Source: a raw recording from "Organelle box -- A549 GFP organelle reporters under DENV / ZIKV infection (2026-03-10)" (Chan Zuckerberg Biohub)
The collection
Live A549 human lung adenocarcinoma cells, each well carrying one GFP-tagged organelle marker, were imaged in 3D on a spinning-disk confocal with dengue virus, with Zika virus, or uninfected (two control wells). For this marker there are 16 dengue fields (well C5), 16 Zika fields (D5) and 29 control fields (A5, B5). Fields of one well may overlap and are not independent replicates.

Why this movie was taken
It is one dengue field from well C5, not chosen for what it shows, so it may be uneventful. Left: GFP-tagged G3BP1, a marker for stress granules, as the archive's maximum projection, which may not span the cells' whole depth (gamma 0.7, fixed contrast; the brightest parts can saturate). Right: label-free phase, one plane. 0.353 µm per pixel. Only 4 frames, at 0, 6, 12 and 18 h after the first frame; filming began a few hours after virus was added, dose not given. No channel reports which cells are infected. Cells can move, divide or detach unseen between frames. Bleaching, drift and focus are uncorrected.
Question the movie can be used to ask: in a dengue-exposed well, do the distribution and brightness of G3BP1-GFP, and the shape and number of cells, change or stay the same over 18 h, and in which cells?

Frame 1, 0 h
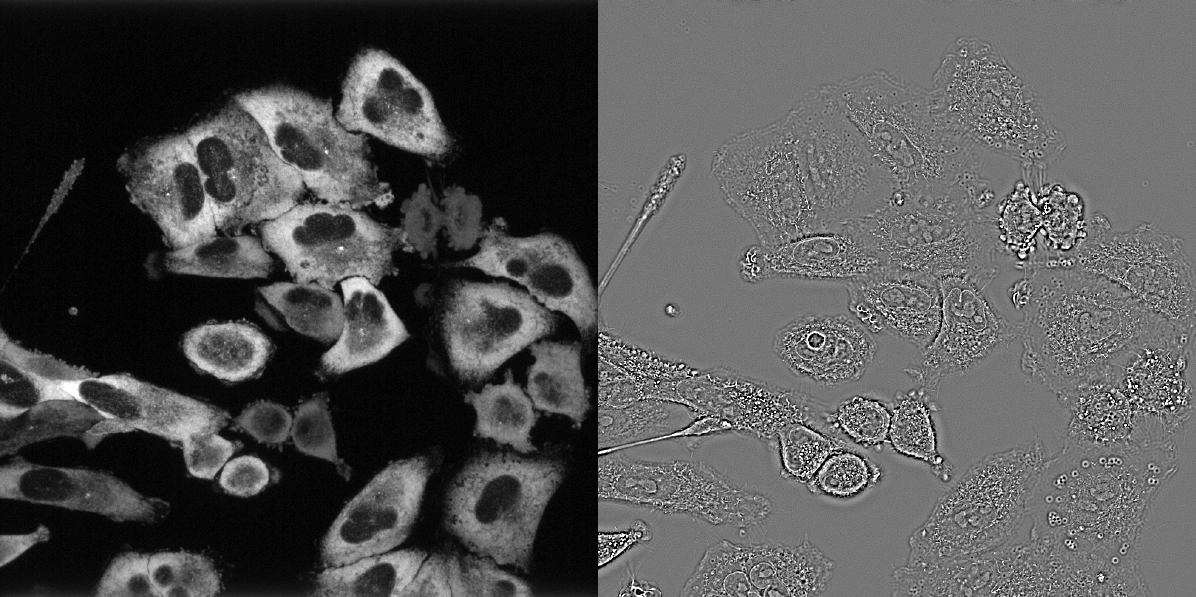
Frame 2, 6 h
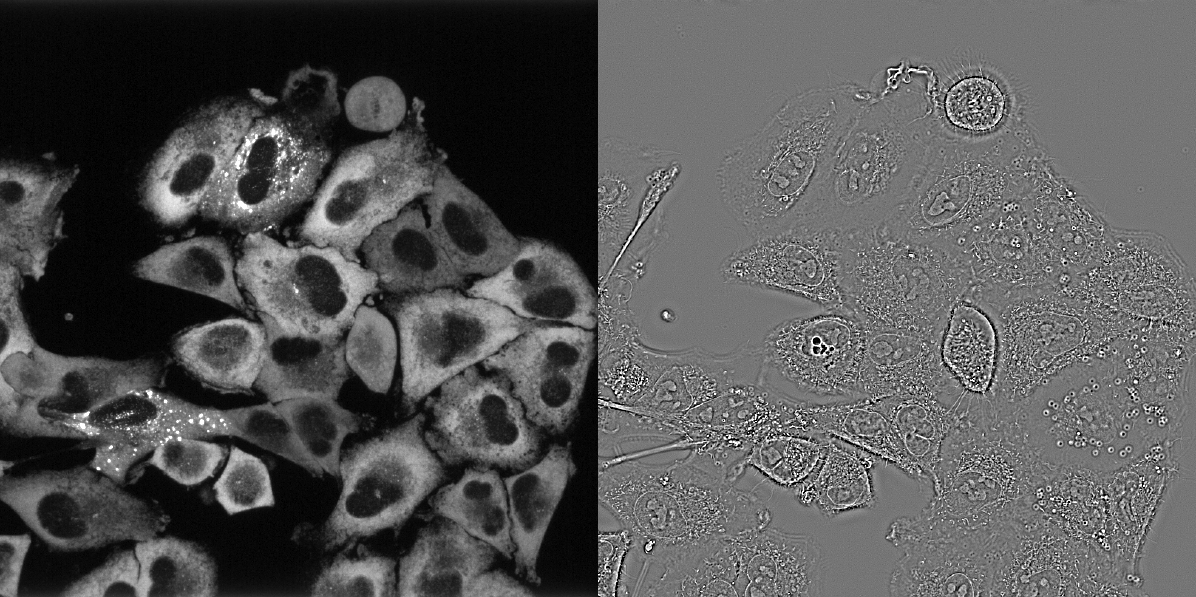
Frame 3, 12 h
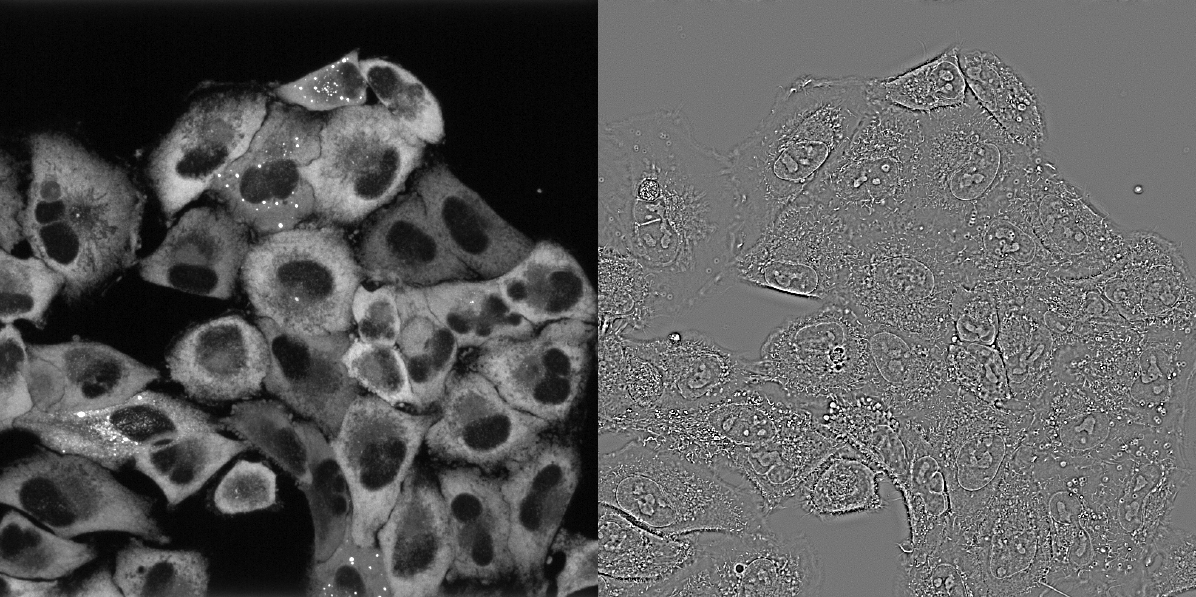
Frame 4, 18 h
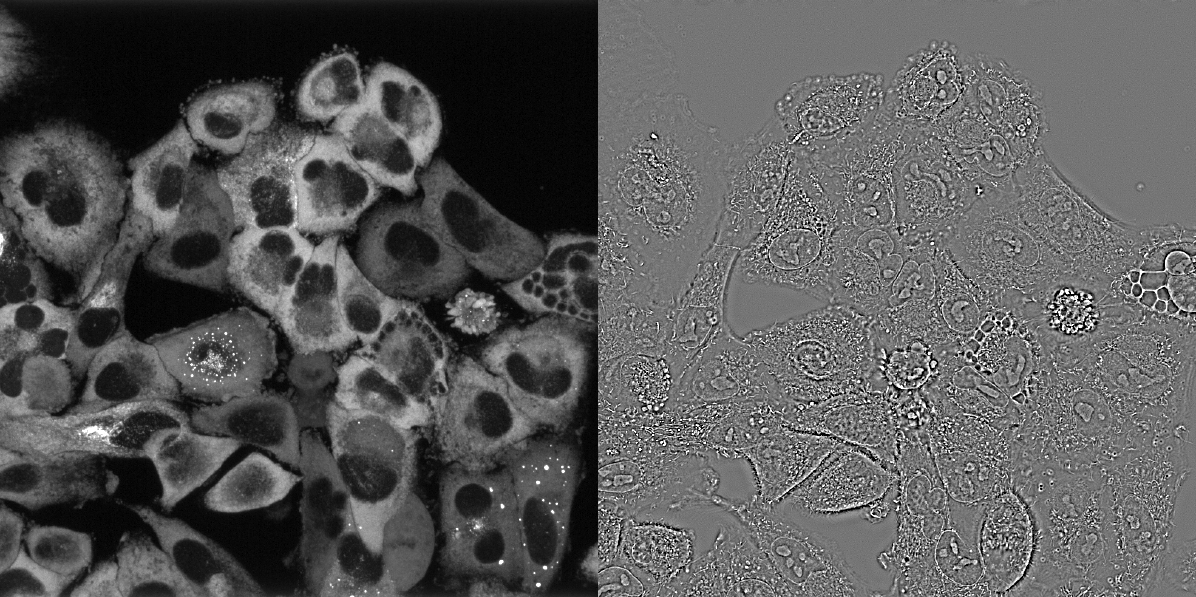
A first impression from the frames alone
One cell never resolves its foci and gathers G3BP1 into a juxtanuclear patch. The frames show round spread foci at 6 h, one-sided clusters at 12 h and a dense irregular patch beside the nucleus at 18 h, while the upper cell clears its large foci over the same period. This implies at least two fates after assembly. The patch could be stalled granules carried along microtubules to an aggresome, or G3BP1 held by viral RNA or proteins at remodelled ER. The earlier comparison found similar patches in a second dengue field and none in four uninfected fields, which makes it more than a single odd cell.

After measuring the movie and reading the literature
Stress-granule protein patches beside nuclei in infected wells
In one cell of a dengue-exposed well, scattered clumps of the stress-granule protein G3BP1 gave way over 12 hours to one bright patch beside the nucleus; such patches were seen in all four virus-exposed fields examined and neither of two uninfected ones, and three of four patches traced back had no visible clumps nearby six hours earlier.

No channel reports infection, ER or viral products, so cause and mechanism are untested here; what follows is about appearance and order.

The first reader's description holds. In the elongated cell at lower left, G3BP1 is diffuse at 0 h, in scattered round foci at 6 h, one-sided at 12 h and in one irregular patch beside the nucleus at 18 h. Phase nucleoli support one and the same cell from 6 to 18 h. Foci components fall 42, 19, 9, spread shrinks 16.9, 8.6, 4.4 µm, and the largest holds 86% of foci area at the end. 'Never resolves' overstates: foci signal falls from 15% to 7.5% of the cytoplasm, with saturation hiding the true peak. Overlap of two cells is unlikely, but the maximum projection could stack granules into a patch or miss some.

The patch is not peculiar to this cell. Patches appear in 4 of 4 virus-exposed fields (three dengue, one Zika) and 0 of 2 uninfected fields. In a shuffled gallery about 9 cells were called patch cells, all from 141 infected crops and none from 69 control crops, though I had seen the fields. With one dengue and one Zika well this is association, not proof. An automatic patch finder did not separate the conditions and was rejected.

Tracing back weakens simple gathering. Of four patches followed, three (two cells in DENV_9, one in DENV_1) had no discrete foci nearby six hours earlier, only a smooth zone, then rose from 0.6-1.2 to 1.8-3.3 times their surroundings. The fourth, the focal cell, did have foci. Of three dispersed-foci cells followed, one ended in a patch, one as fine puncta and one kept foci. Against a 'zone fills' reading: one halo beside a patch cell stayed unenriched at 0.91, and one DENV_9 cell with a smooth zone appears to show dispersed foci instead. Six-hour gaps could hide granules.

I favour G3BP1 held at a virus-remodelled juxtanuclear region (0.45) over granules carried to an aggresome (0.25). Nearest in print: G3BP1 colocalises with Zika dsRNA in fixed cells (PMC6613768), and flavivirus compartments converge at the nucleus in live cells (PMC10754076). In wild-type A549, dsRNA induces RNase L bodies rather than stress granules (PMC10830107), so the round foci may not be classical stress granules. The record reports none of this.

What is left is the order of events in single live cells. dsRNA or NS3 stain, an ER marker, the 3D stacks and imaging every 10-20 minutes between 12 and 18 h would decide it.

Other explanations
1. Dispersed granules gather beside the nucleus (aggresome-like, microtubule-driven), 0.25 overall, higher for the focal cell. For: spread 16.9 to 4.4 µm in 1 cell; in the DENV_1 cell round foci lean to one side at 18 h. Against: 3 of 4 traced patches had no nearby foci 6 h before; of 3 dispersed-foci cells followed, 1 ended in a patch, 1 as fine puncta, 1 kept foci. Published Zika compartment convergence did not need microtubules. Untested: microtubules, vimentin, p62.
2. Round foci and patches are separate assemblies, e.g. RNase L-dependent bodies (wild-type A549 form these rather than stress granules with dsRNA; PMC10830107) plus another juxtanuclear pool, 0.18. Compatible with the best explanation; some ZIKV_8 cells at 18 h show both.
3. Aggregate of sick or crowded cells, 0.1. For: infected fields hold vacuolated and blebbing cells. Against: focal and traced patch cells are spread with intact nuclei; controls crowd without patches.
4. Overlap, stacking in projection, saturation or wrong identity between frames, 0.02 for the whole pattern. Against: granular texture, several cells and fields, none in controls under the same projection.

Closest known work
Nearest: PMC6613768 (opened by passage): fixed Zika-infected cells; G3BP1 goes from diffuse to strongly colocalised with dsRNA and is isolated with replication complexes. Same: infection moves G3BP1 to virus sites. Differs: Zika, fixed and stained, no per-cell time course. Left as new: only the live order of events in single cells of a dengue-exposed well.
PMC10754076 (opened): live Zika-infected HeLa; ER clusters grow, merge, move inward and converge in perinuclear main compartments, independent of microtubules and actin. Same geometry; my search in it returned no G3BP1 passage.
PMC13336449 (opened): sfRNA condensates contain G3BP1; perinuclear replication compartments in A549. Differs: no G3BP1 time course found.
PMC10830107 (opened): A549 G3BP1 granules with Zika or West Nile virus; wild-type A549 form RNase L bodies after dsRNA.
PMC4081823 (opened): DENV-2 in HuH-7, only slight stress-granule formation (TIAR); differs from the G3BP1 foci seen here.
PMC5225315 (opened): translation repression without the stress response in dengue and Zika; no G3BP1 localisation passage found.
PMC8177694 (opened): DENV-infected A549 and RNase L; no G3BP1 passage returned.
PMC8857493, PMC12282152, PMC11962251, PMC6594655 (not opened, abstracts only): granule disassembly in flavivirus infection; G3BP recruited to replication sites of other viruses.

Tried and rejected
A check printed nothing (cause not shown, probably a slow filter timing out) and was replaced. The automatic patch finder of a check flagged bright cell corners in controls as well as infected fields: as a measurement it does not separate them (18 h: 8, 12, 9, 2 in infected; 4, 6 in controls) and is rejected. The dense-cluster detector of a check missed the visible focal patch at 18 h, failing its positive control, so its zeros in controls are not used. Its foci counts at 18 h (72, 93, 114, 86 infected; 16, 23 controls) are usable for small foci, but earlier counts overlap: 0 h 33, 26, 25, 17 against 27, 25; 6 h 85, 40, 19, 33 against 6, 45; and they are not normalised by cell number. 'Two fates' cannot be established from 3 followed cells. Only 210 of 807 candidate crops were scored; only 5 of 9 offered extra movies could be opened.

